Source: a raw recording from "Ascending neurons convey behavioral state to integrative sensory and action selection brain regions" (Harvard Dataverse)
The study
The authors screen ascending neurons, which run from the fly's ventral nerve cord to the brain, imaging their axons in the neck connective while the fly behaves.

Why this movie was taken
Each video shows one driver line; different lines label different neurons and are not controls for each other. Here an adult female Drosophila is tethered on a spherical treadmill. Top: side camera, fly facing right, scale unknown. Bottom: simultaneous two-photon cross-section of the connective; cyan is OpGCaMP6f (calcium), red is tdTomato (activity-independent), whitish where both are bright. White outlines and magenta numbers 0–2 are burned-in axon ROI marks and can hide part of an axon. About 0.32 µm/pixel horizontally; vertical scale unknown. 300 frames at 30 frames/s (9.97 s); the two-photon image updates only about 2.3 times/s. No CO2 puff is recorded. The window (seconds 73–83 of a 150 s composite) was picked automatically from the fluorescence traces. The panel is noisy, compressed and not dF/F, so small changes may be invisible; black or warped margins are probably padding or motion correction.

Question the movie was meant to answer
Does calcium signal in these axons vary with what the fly is doing, and if so, with which behaviours?

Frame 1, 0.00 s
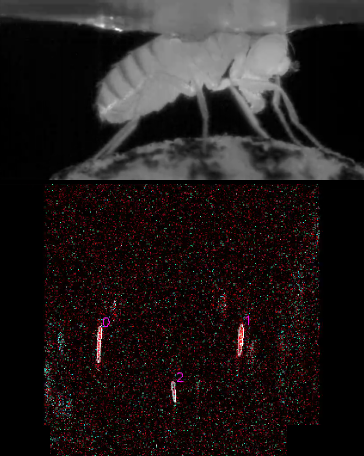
Ascending neurons carry news of the body to the brain: their cell bodies and dendrites lie in the ventral nerve cord, where leg sensory and motor circuits also sit, and their axons climb through the neck connective. Here R70H06-Gal4 drives two reporters in a few such axons. When an axon fires, calcium enters through voltage-gated channels, binds OpGCaMP6f and brightens it; tdTomato ignores calcium and shows where the axon is even when it is silent. GCaMP6f generally decays over hundreds of milliseconds, so with the slow image updates it reports bouts of activity rather than single spikes or steps. The experiment asks whether calcium in these axons rises with walking, grooming or other actions, or during rest.

The fly now holds a standing-like posture, with its visible legs extended down to the ball, although one frame cannot separate a pause from a moment of slow walking. Axons 0 and 1, placed on opposite sides of the connective and probably a left-right pair, show mainly tdTomato with little GCaMP signal, which suggests low calcium. Axon 2, nearer the midline, is too thin inside its outline to judge. This is a provisional baseline, since resting GCaMP brightness also depends on expression.

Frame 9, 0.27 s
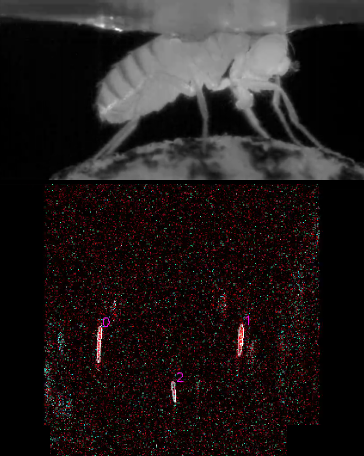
The fly is standing still and moving its proboscis, so feeding-apparatus muscles are active while walking is off. All visible legs keep their footholds and the ball's pattern does not shift, which favours the pause over the slow walking left open earlier. The proboscis was already lowered beneath the head at the start and drops a little further until about 0.10 s, so an extension is just being completed. It holds there briefly, then from about 0.20 s its tip swings quickly backward toward the thorax, crossing the nearest leg. This is probably the haustellum folding back or retracting after the extension, although a side view cannot exclude a further stroke. Proboscis motor neurons sit in the brain's subesophageal zone, so the movement can run without leg stepping.

Whether the axons respond is still unknown: the two-photon image, down to its noise, is the one from 0.00 s, so it cannot yet report on this movement. Any calcium change could appear only at the next update.

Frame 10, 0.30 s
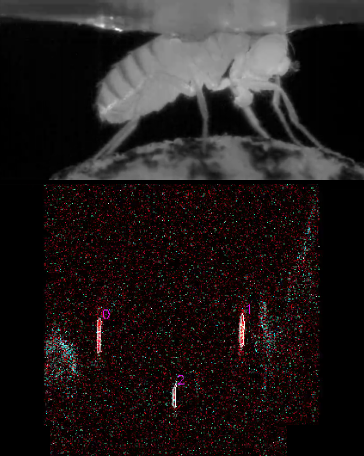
The fly keeps standing while its proboscis finishes the backward swing: the tip moves only slightly further up and back, and every visible foot holds its place on the ball. This fits the folding or retraction suggested earlier better than a new stroke.

The first fresh two-photon image shows no clear calcium response to this movement. Axons 0 and 1 still show mainly tdTomato inside their outlines, so neither seems strongly recruited, although one slow update could miss a brief or delayed rise. Axon 2 remains unreadable beneath its outline.

The connective itself has shifted: axons 0 and 1 lie further up in the section while axon 2 lies slightly lower, so the tissue has moved unevenly. Proboscis and neck muscles may be pulling on it. Diffuse GCaMP-channel signal also strengthens lateral to axons 0 and 1, but probably comes from border tissue entering the imaging plane, so it is not evidence of axonal firing.

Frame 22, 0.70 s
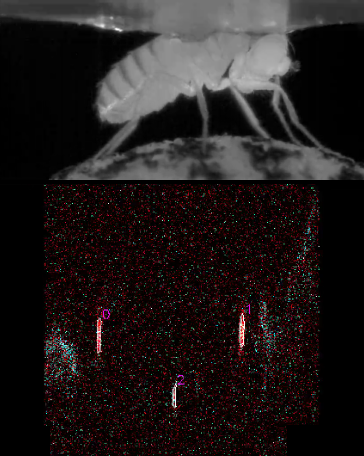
The fly completes its proboscis retraction, which settles the question left open earlier: the backward swing was the folding stage, not a new stroke. The folded proboscis still hangs beneath the head at 0.37 s, is drawn most of the way up by 0.43 s and is tucked against the head by about 0.57 s, where it stays. Folding first and lifting second fits the two joints of the organ: haustellum muscles probably fold the tip, then rostrum retractors pull the whole structure into the head. In other work, separate motor neurons in the subesophageal zone drive these joints (PMC7316511).

All visible feet and the ball's pattern stay put, so standing continues and the fly is now quiet from about 0.57 s.

The axons' response to the final withdrawal is unknown, because the two-photon image is still the 0.30 s one. The next update could catch calcium lingering from the retraction or the start of rest.

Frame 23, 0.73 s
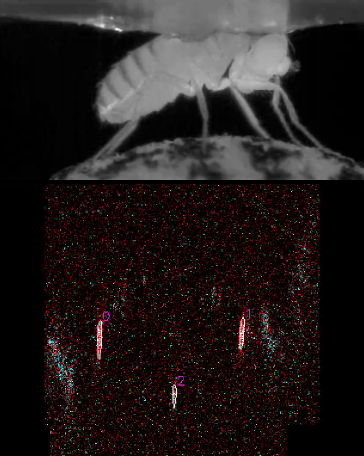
The fly stays quiet with its proboscis tucked and all visible feet planted, and the new two-photon image shows no clear calcium response after the retraction. Axons 0 and 1 still show mainly tdTomato inside their outlines, so neither a strong lingering signal from the proboscis movement nor a strong rise at the onset of rest is evident. A small or short-lived change could still be missed, and axon 2 remains hard to read. This weakly argues against strong recruitment by this proboscis movement, but says nothing yet about walking or grooming.

The connective has shifted again: axons 0 and 1 sit slightly lower, partly reversing their earlier upward shift, perhaps as proboscis or neck muscles relax. Axon 2 does not return with them, so this is not a simple recoil. The lateral GCaMP-channel tissue also changes shape, and faint patches appear medial to axons 0 and 1. Tissue entering the imaging plane probably explains both better than new firing.

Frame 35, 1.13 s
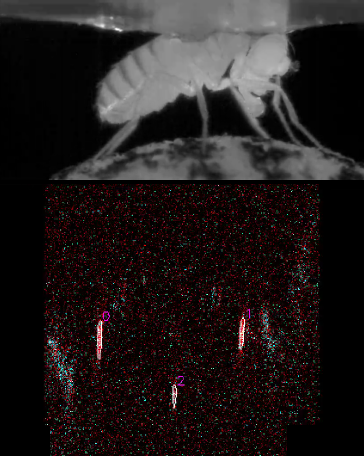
The fly begins a new proboscis extension while standing, ending a rest of about 0.4 s. The proboscis is tucked through 0.87 s, peeks out beneath the head by 0.93 s, then drops quickly until about 1.07 s and more slowly to 1.13 s. It emerges with its tip still behind the forelegs, so rostrum muscles are probably lowering the whole organ before the haustellum unfolds, roughly the reverse of the earlier retraction. All visible feet hold and the ball does not turn, so the feeding motor program is again running without stepping.

A second cycle so soon suggests repeated extensions, but what drives it is unknown: no food is visible, and an internally generated rhythm is only one possibility.

The axons' response cannot be read yet, because the two-photon image is still the 0.73 s one, taken before this extension began. The next update could test whether proboscis extension, rather than retraction, recruits them.

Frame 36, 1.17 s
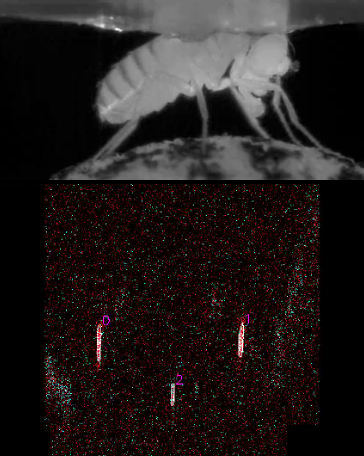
The fly holds its newly extended proboscis almost still beneath the head while standing, so the fast lowering has given way to a brief hold or a slow phase. The haustellum does not visibly unfold further, and all visible feet stay planted.

The new two-photon image, the first since this extension began, shows no clear calcium response. Axons 0 and 1 remain mainly tdTomato within their outlines, so extension, like retraction, does not seem to recruit them strongly. GCaMP could still be rising, or a small change could be lost in the noise. Axon 2 remains too narrow and covered to judge.

The connective deforms again: axons 0 and 1 move down while axon 2 moves slightly up, the opposite of the shift during the earlier retraction. Opposing pulls from proboscis or neck muscles could explain this, but one cycle is weak evidence. The lateral GCaMP-channel tissue also moves and fades on axon 1's side, more likely from tissue leaving the imaging plane than from less firing.

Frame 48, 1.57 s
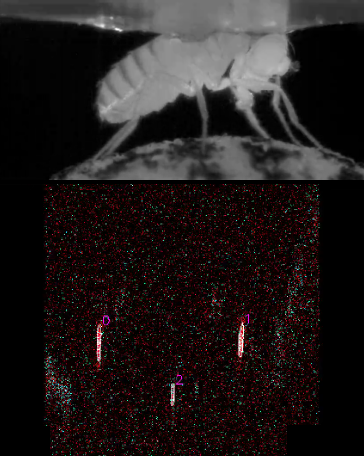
The fly ends its brief hold and swings its proboscis backward while standing, repeating the stroke seen in the first cycle. The proboscis stays nearly still until about 1.30 s, then its tip moves back toward the thorax from about 1.37 s, crosses the nearest leg by 1.50 s, and slows by 1.57 s without being withdrawn. The two backward swings begin about 1.2 s apart and follow a similar path, which favours a repeated motor program over an isolated movement, though two cycles cannot establish a rhythm.

The forward unfolding expected earlier does not visibly occur before this swing. Either the haustellum was already partly unfolded and now folds back, or the whole lowered organ rotates; a side view cannot separate these.

All visible feet hold and the ball stays still. The axons' response is unknown, because the two-photon image is still the 1.17 s one and predates the swing.

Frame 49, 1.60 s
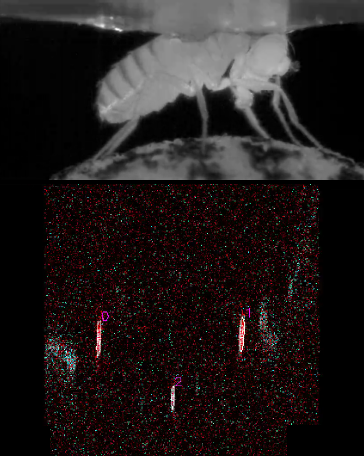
The fly pauses or nearly pauses with its proboscis swung back against the nearest leg. The tip barely moves from its 1.57 s position, and all visible feet stay planted, so standing continues.

The new two-photon image, the first since this swing began, shows no clear calcium response. Axons 0 and 1 still show mainly tdTomato, so a second backward swing passes without obvious recruitment, although a small or late rise could be missed. Axon 2 remains unreadable.

The connective repeats its earlier deformation: axons 0 and 1 move up, axon 2 moves slightly down, and GCaMP-channel tissue lateral to both outer axons becomes more distinct, as at the same stage of the first cycle. This recurrence strengthens the idea that proboscis or neck muscles pull on the connective, though two cycles and imperfect motion correction leave it unproven. The lateral brightening, now twice linked with tissue shift, is more likely structure entering the imaging plane than firing.

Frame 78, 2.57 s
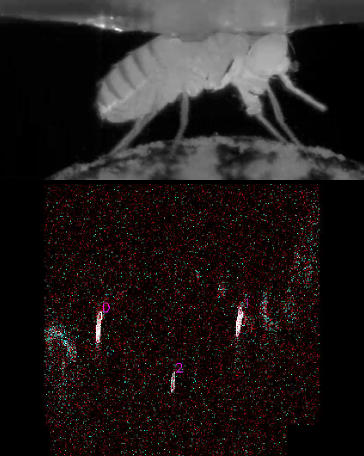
The fly breaks its standing pause and starts stepping, probably forward while curving away from the camera, and axons 0 and 1 gain calcium for the first time. Its proboscis first completes the second retraction, tucked by 1.93 s, then extends a third time from about 2.33 s with the feet still planted. The ball begins to move near 2.43 s. By 2.57 s one foreleg is lifted and reaching forward, the near middle foot has moved backward and the near side of the ball has run rearward, turning the fly by roughly 10 degrees with a smaller forward component. Leg circuits in the ventral nerve cord are now active alongside the feeding motor program.

In the image that arrives at 2.47 s the GCaMP-to-tdTomato ratio inside both outlines rises from about 0.7 to 0.9, so GCaMP has probably risen on both sides. The outlines have also shrunk and could exaggerate this. Two earlier proboscis cycles gave no such change, so recruitment by stepping is the better guess, but the proboscis is out too and one slow image arriving as the ball starts to move cannot order calcium against step onset. Axon 2 stays unreadable. The connective moves up again, probably with body movement.

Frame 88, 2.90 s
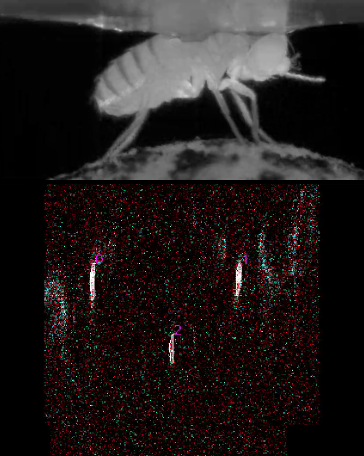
The fly's turning walk stops after a short burst and then begins to reverse: the near side of the ball runs rearward until about 2.73 s, turning the fly about 18 degrees further from the camera, comes to rest near 2.80 s, and starts to run forward by 2.87 s. Leg circuits are therefore switching toward a turn in the opposite direction. Meanwhile one foreleg keeps reaching and moving rapidly up and down in the air. The middle leg lifts by 2.63 s and joins the forward supports by 2.67 s, then at least one supporting leg bends by 2.90 s. The waving could be searching or step preparation; the foreleg does not rub the head or another leg, so grooming is not evident. The proboscis is withdrawn by about 2.73 s.

In the new two-photon image, axons 0 and 1 keep their mixed signal and it strengthens slightly, inside outlines that have lengthened, which makes outline shrinkage a weaker explanation. Calcium therefore probably remains raised on both sides with the proboscis tucked, favouring leg activity, although lingering GCaMP could contribute. Axon 2 remains uncertain.

All three axons shift upward together, several times further than during the proboscis cycles, probably because body movement displaces the whole connective.

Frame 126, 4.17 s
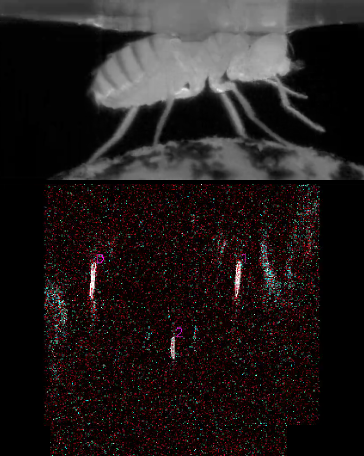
The fly first turns toward the camera on its middle and hind legs, then settles into a stance that frees both forelegs, probably to rub them together. Between 2.90 and 3.17 s the near side of the ball runs forward through about 35 degrees; the near feet are carried forward while the far middle and hind feet are carried rearward, so the two sides push in opposite directions. Both forelegs are in the air by 3.03 s. A small swing the other way, about 8 degrees, follows by 3.40 s, and after that the supports and ball stay nearly still. The forelegs are held in front of the head, rising, falling and repeatedly overlapping, so rubbing is a better guess than the searching or step preparation considered earlier, although contact is not resolved and no head sweeps are evident. Leg circuits have shifted from turning to foreleg movement over a stable base.

Axons 0 and 1 look strongly mixed in the 3.37 s image, but in the 3.80 s one more tdTomato shows and the GCaMP-to-tdTomato ratio falls from above 0.9 to about 0.85 in both. Calcium is probably falling after the turn even as the forelegs keep moving, which weakly favours body turning and stepping over foreleg motion itself. Slow GCaMP decay keeps this uncertain. Axon 2 remains unreadable; faint patches beside it are probably tissue entering the plane.

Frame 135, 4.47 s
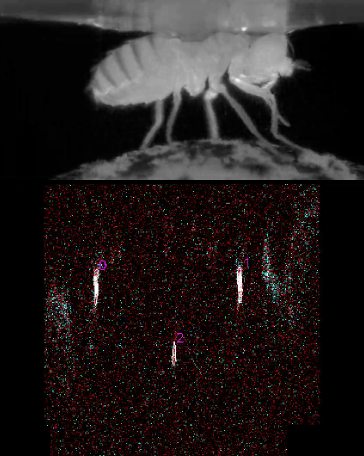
The fly abandons the foreleg movement and starts to turn toward the camera again. Both forelegs are still held in the air at 4.20 s, but the near one has its foot on the ball by 4.27 s while the other reaches forward, then swings down beneath the head by 4.40 s. The near side of the ball runs forward, turning the fly about 15 degrees by 4.47 s; the near middle foot is carried forward with it while the far middle foot is carried rearward. The far hind leg stretches far back at 4.33 s and has swung forward by 4.37 s, a fast return stroke. Legs on the two sides therefore push in opposite directions, as expected for a turn nearly on the spot rather than forward walking.

Axons 0 and 1 look more strongly mixed in the image that arrives at 4.23 s, when the GCaMP-to-tdTomato ratio climbs from about 0.85 to above 0.95 in both, suggesting that GCaMP rises again on both sides as turning begins. This second pairing strengthens the link with stepping over foreleg motion. However, this one image, held through 4.47 s, arrives within 0.1 s of the first ball movement and cannot order calcium against step onset. Axon 2 remains unreadable. All three axons shift down together, probably as body movement displaces the connective.

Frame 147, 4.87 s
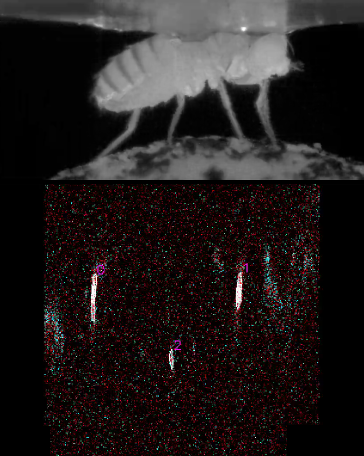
The fly keeps turning toward the camera until about 4.70 s, another 19 degrees or so, then briefly steps straight forward. In the turn the near side of the ball runs forward while a far hind foot is carried steadily rearward. From 4.73 to 4.87 s the ball instead rolls rearward beneath the body by about 5 degrees with almost no turning, as expected when legs on both sides push the body forward together. Foreleg reaches to about head height recur between 4.60 and 4.80 s, and the visible forefeet are at or near the ball by 4.87 s. The reaches accompany stepping, so they look like exaggerated swings or probing for a foothold rather than a return to rubbing. The proboscis stays tucked.

Axons 0 and 1 still show a strongly mixed signal in the image that arrives at 4.67 s, although axon 1 shows slightly more tdTomato. Axon 0 keeps its mixed signal inside a longer outline, which weakens the outline-whitening explanation. Calcium is therefore probably still raised on both sides during turning without proboscis extension, although slow GCaMP decay could contribute; the image predates the forward step. Axon 2 remains unreadable. All three axons shift down again, probably as leg movement displaces the whole connective.

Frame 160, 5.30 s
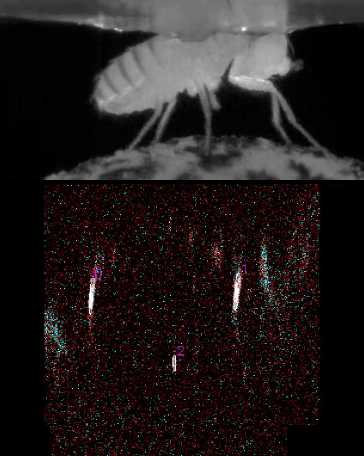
The fly turns toward the camera again, then stops advancing and shifts slightly backward. Until about 5.03 s the near side of the ball runs forward, turning the fly roughly 18 degrees while it still advances a little. One foreleg reaches straight ahead at head height by 5.00 s and lands by 5.07 s. By 5.17 s both forefeet are planted well ahead and the hind feet behind, a splayed stance that may brake the body. From about 5.07 s the ball rolls forward beneath the fly as well as turning, and from 5.24 to 5.30 s the visible middle and hind feet travel forward together with it, the reverse of forward walking. The backward roll totals only about 5 degrees, a small part of a body length, so it is better called a backward shift than a backward walk. A middle leg is lifted and folded by 5.30 s, so stepping continues.

Axons 0 and 1 keep strongly mixed signal in the image that arrives at 5.10 s, so calcium probably stays raised on both sides through turning and forward stepping. That image predates most of the backward shift and cannot show whether direction matters. Axon 2 remains unreadable. A patch medial to axon 1 brightens in tdTomato, supporting tissue entering the plane over firing.

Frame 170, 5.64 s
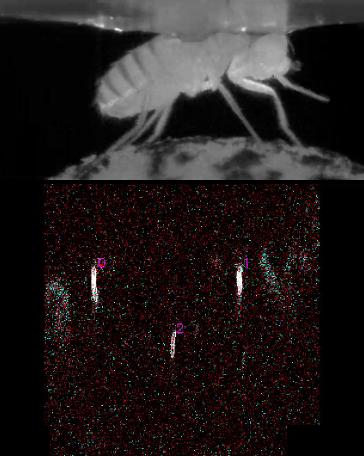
The fly makes its fastest movement so far, a sharp turn toward the camera of roughly 90 degrees in a third of a second, with only a small backward component of about 7 degrees. The near side of the ball streams forward and carries the near middle foot with it, while the far middle and hind feet are carried rearward over the same time. Opposite strokes on the two sides identify this as turning nearly on the spot, so the backward shift seen at 5.30 s has become part of a turn rather than a sustained backward walk. Lifted forelegs extend to about head height between supports. In other work on walking flies, different descending neurons shorten strides on the inside of a turn and lengthen them on the outside (PMC12778575); what triggers this turn is unknown.

Axons 0 and 1 keep a strongly mixed tdTomato and GCaMP signal in the image that arrives at 5.53 s, with a GCaMP tint at the lower end of axon 0. Calcium therefore probably remains high on both sides through the turn, although lingering GCaMP could contribute. Axon 2 remains unreadable. All three axons shift up together, and the tdTomato patch medial to axon 1 fades, probably as leg movement displaces the connective.

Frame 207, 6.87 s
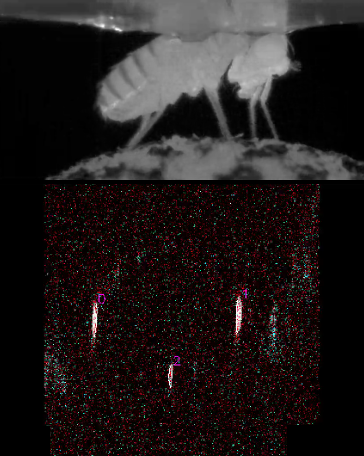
The fly keeps turning toward the camera until about 6.50 s, roughly another 105 degrees with little net forward or backward progress, then comes to a stop and begins a fourth proboscis extension. Its legs change supports repeatedly. The last clear shift, between 6.53 and 6.67 s, carries the fore and middle feet rearward with the ball, a short straight forward push. From 6.67 s the feet and ball stay nearly still, and by 6.87 s the proboscis has begun to drop behind the forelegs. Leg propulsion has given way to standing with the feeding motor program.

Axons 0 and 1 reach their strongest GCaMP signal so far in the 5.97 s image, in mid-turn, and stay largely mixed in the 6.43 s one, but the new 6.87 s image shows more tdTomato inside both outlines. GCaMP is therefore probably falling on both sides after stepping, even as the proboscis extends, which strengthens the stepping link over a proboscis one. Slow decay blurs the timing. The axons' downward shift could contribute, but at 5.97 s they lay at nearly the same height as at 3.80 s with a clearly higher ratio, so displacement alone is a poor explanation. Axon 2 remains unreadable.

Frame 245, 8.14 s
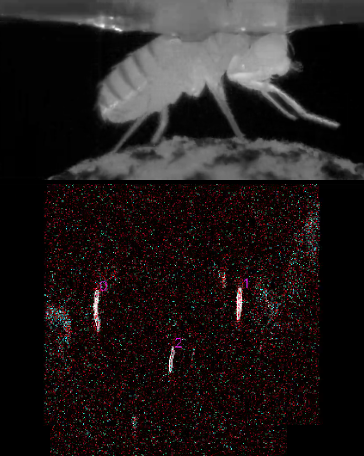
The fly holds its fourth proboscis extension while standing, then makes a short turn away from the camera and frees both forelegs again. The proboscis drops further by about 7.00 s, lifts slightly, and lowers again before 7.67 s, so it makes small movements within one long extension while the ball stays nearly still. It is mostly withdrawn by 7.87 s. From 7.63 to 7.90 s the near side of the ball runs rearward, a turn of about 18 degrees, and a middle leg steps forward. One foreleg lifts by 7.83 s and the other by 8.07 s, and by 8.14 s both extend close together in front of the head over a nearly still middle- and hind-leg base. Leg circuits have probably returned to the earlier foreleg stance, but rubbing is not resolved.

Axons 0 and 1 show clear tdTomato in the image held from 7.30 to 7.70 s, with axon 1 back near its resting ratio and axon 0 still partly raised, so the proboscis hold again passes without strong recruitment. In the 7.73 s image both look more mixed, axon 1 more clearly, perhaps because GCaMP rises as the turn begins. However, changed outlines and an upward shift of all three axons make this tentative. Axon 2 remains unreadable.

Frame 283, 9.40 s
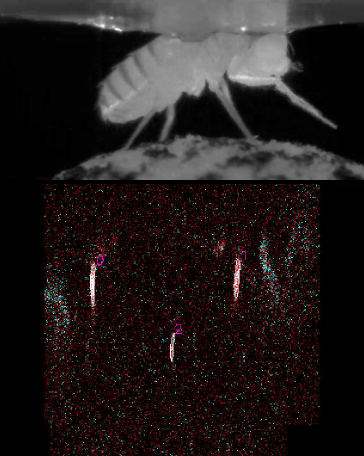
The fly keeps both forelegs free over a stable base, and their movement now looks like foreleg rubbing. The distal segments repeatedly cross, overlap and separate again, often within one to three frames, and the pair rises to about head height near 8.57–8.67 s before dropping, with no visible head sweeps. Repeated crossing favours rubbing over searching, although sliding contact is still unresolved. The supporting feet drift slightly forward with the ball, mostly before 8.57 s, without visible stepping, probably a small postural adjustment. The proboscis stays tucked.

Axon 0 stays moderately mixed throughout, above its resting level but below its level in the large turn, and axon 1 does so until the 9.03 s image, which shows more tdTomato again. Calcium therefore probably stays partly raised for about a second of foreleg movement without walking. After the stop near 6.67 s, axon 1 had nearly returned to rest in about 0.6 s, so lingering GCaMP alone explains this less easily. My earlier preference for locomotion over foreleg motion now looks too strong: these axons may report leg movement more broadly, but foreleg motion more weakly. Tissue motion still limits this inference, and axon 2 remains unreadable. All three axons shift up by 8.17 s, then hold roughly steady, as expected once the body quietens.

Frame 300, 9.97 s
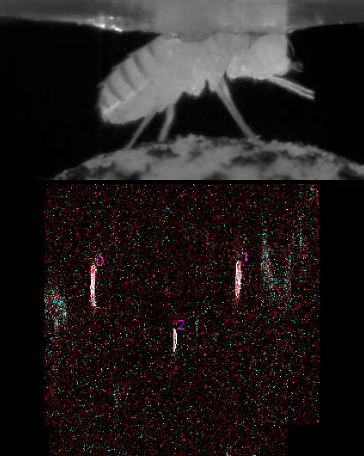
The fly keeps its forelegs together and moves them over a stable base, which strengthens foreleg rubbing over searching. Their distal segments stay overlapped or side by side while their bases separate and close again every few frames, as expected if one leg slides along the other. Their tips draw slightly back toward the head from 9.67 s to 9.87 s, then both legs lift rapidly as a closely aligned pair by 9.97 s. Sliding contact itself is still unresolved. The supporting feet barely move and the ball is almost still.

In the image held from 9.50 s axon 0 already shows more tdTomato, its ratio down from about 0.9 to 0.8, and the 9.93 s image changes little. Axon 1 also stays near 0.8. GCaMP is therefore probably easing on both sides while the forelegs still rub, although it remains above the resting level, and altered outlines and an opposing shift of axons 0 and 2 make this tentative.

Overall, across the window the ratio in axons 0 and 1 tracks how fast the fly turns the ball, so these axons probably report stepping, most of it turning, and foreleg motion more weakly, rather than proboscis extension. This single window cannot separate those fully, and axon 2 remains unreadable.

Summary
Ascending neurons carry information from ventral nerve cord leg circuits to the brain; GCaMP in their axons reports firing as slow calcium changes, while tdTomato marks the axons regardless of activity. The fly first stands and cycles its proboscis (0–2.4 s), and axons 0 and 1, probably a left-right pair, show mainly tdTomato. Stepping begins near 2.43 s, curving away from the camera, and both axons turn mixed, suggesting that GCaMP rises on both sides. A quick turn toward the camera follows (2.9–3.2 s), then the forelegs are lifted, probably to rub, and the mixed signal weakens by 3.80 s. It strengthens again as a new turn toward the camera starts near 4.2 s and peaks at 5.97 s during a long, fast turn (about 5.3–6.5 s) with only brief forward and backward components. After stepping stops, by 6.67 s, more tdTomato shows at 6.87 and 7.30 s during a fourth proboscis extension. A short turn away (7.63–7.90 s) and foreleg rubbing accompany a weaker renewed signal that eases by 9.03 s in axon 1 and 9.50 s in axon 0. The axons therefore probably signal leg activity to the brain.

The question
The movie answers partly: calcium in axons 0 and 1 probably varies with behaviour, most clearly with stepping, which here is mostly turning nearly on the spot. The GCaMP-to-tdTomato ratio inside their outlines is about 0.6–0.7 during standing and proboscis movement and 0.9–1.0 during stepping, and across the updates it rises and falls with ball speed. Both axons rise with turns in both directions, so direction is not separated, and straight forward or backward walking is too brief to judge. Foreleg movement is ambiguous: signal falls at 3.80 s, yet stays partly raised from 8.17 s for about a second. Axon 2 is unreadable. Slow updates, GCaMP decay, tissue motion and outline whitening prevent firm timing, and one fly's 10 s cannot establish a general rule.

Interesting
1. The fly extends its proboscis four times with no visible food, mostly while standing. This could be an internally generated rhythm or a response to an unseen stimulus. I am confident of the movements but not their cause. Longer recordings of fed and starved flies, with proboscis motor neurons silenced, could test this.

2. The connective deforms repeatedly in the first two proboscis cycles, with axon 2 moving opposite to axons 0 and 1, whereas stepping often shifts all three together and several times further. Proboscis or neck muscles may pull on the nerve cord; confidence is moderate to low. Tracking tdTomato in raw, uncorrected volumes alongside proboscis position could test it.

3. Between about 2.8 and 6.5 s the fly turns almost entirely toward the camera side, nearly 300 degrees in all, with near feet carried forward and far feet rearward. I am confident of the turning but not of its cause. Both axons brighten together, so they may report overall leg activity rather than turn direction; confidence is low with one window. Comparing the two axons' ratiometric traces across many left and right turns, with faster imaging and all six legs tracked, could test this.

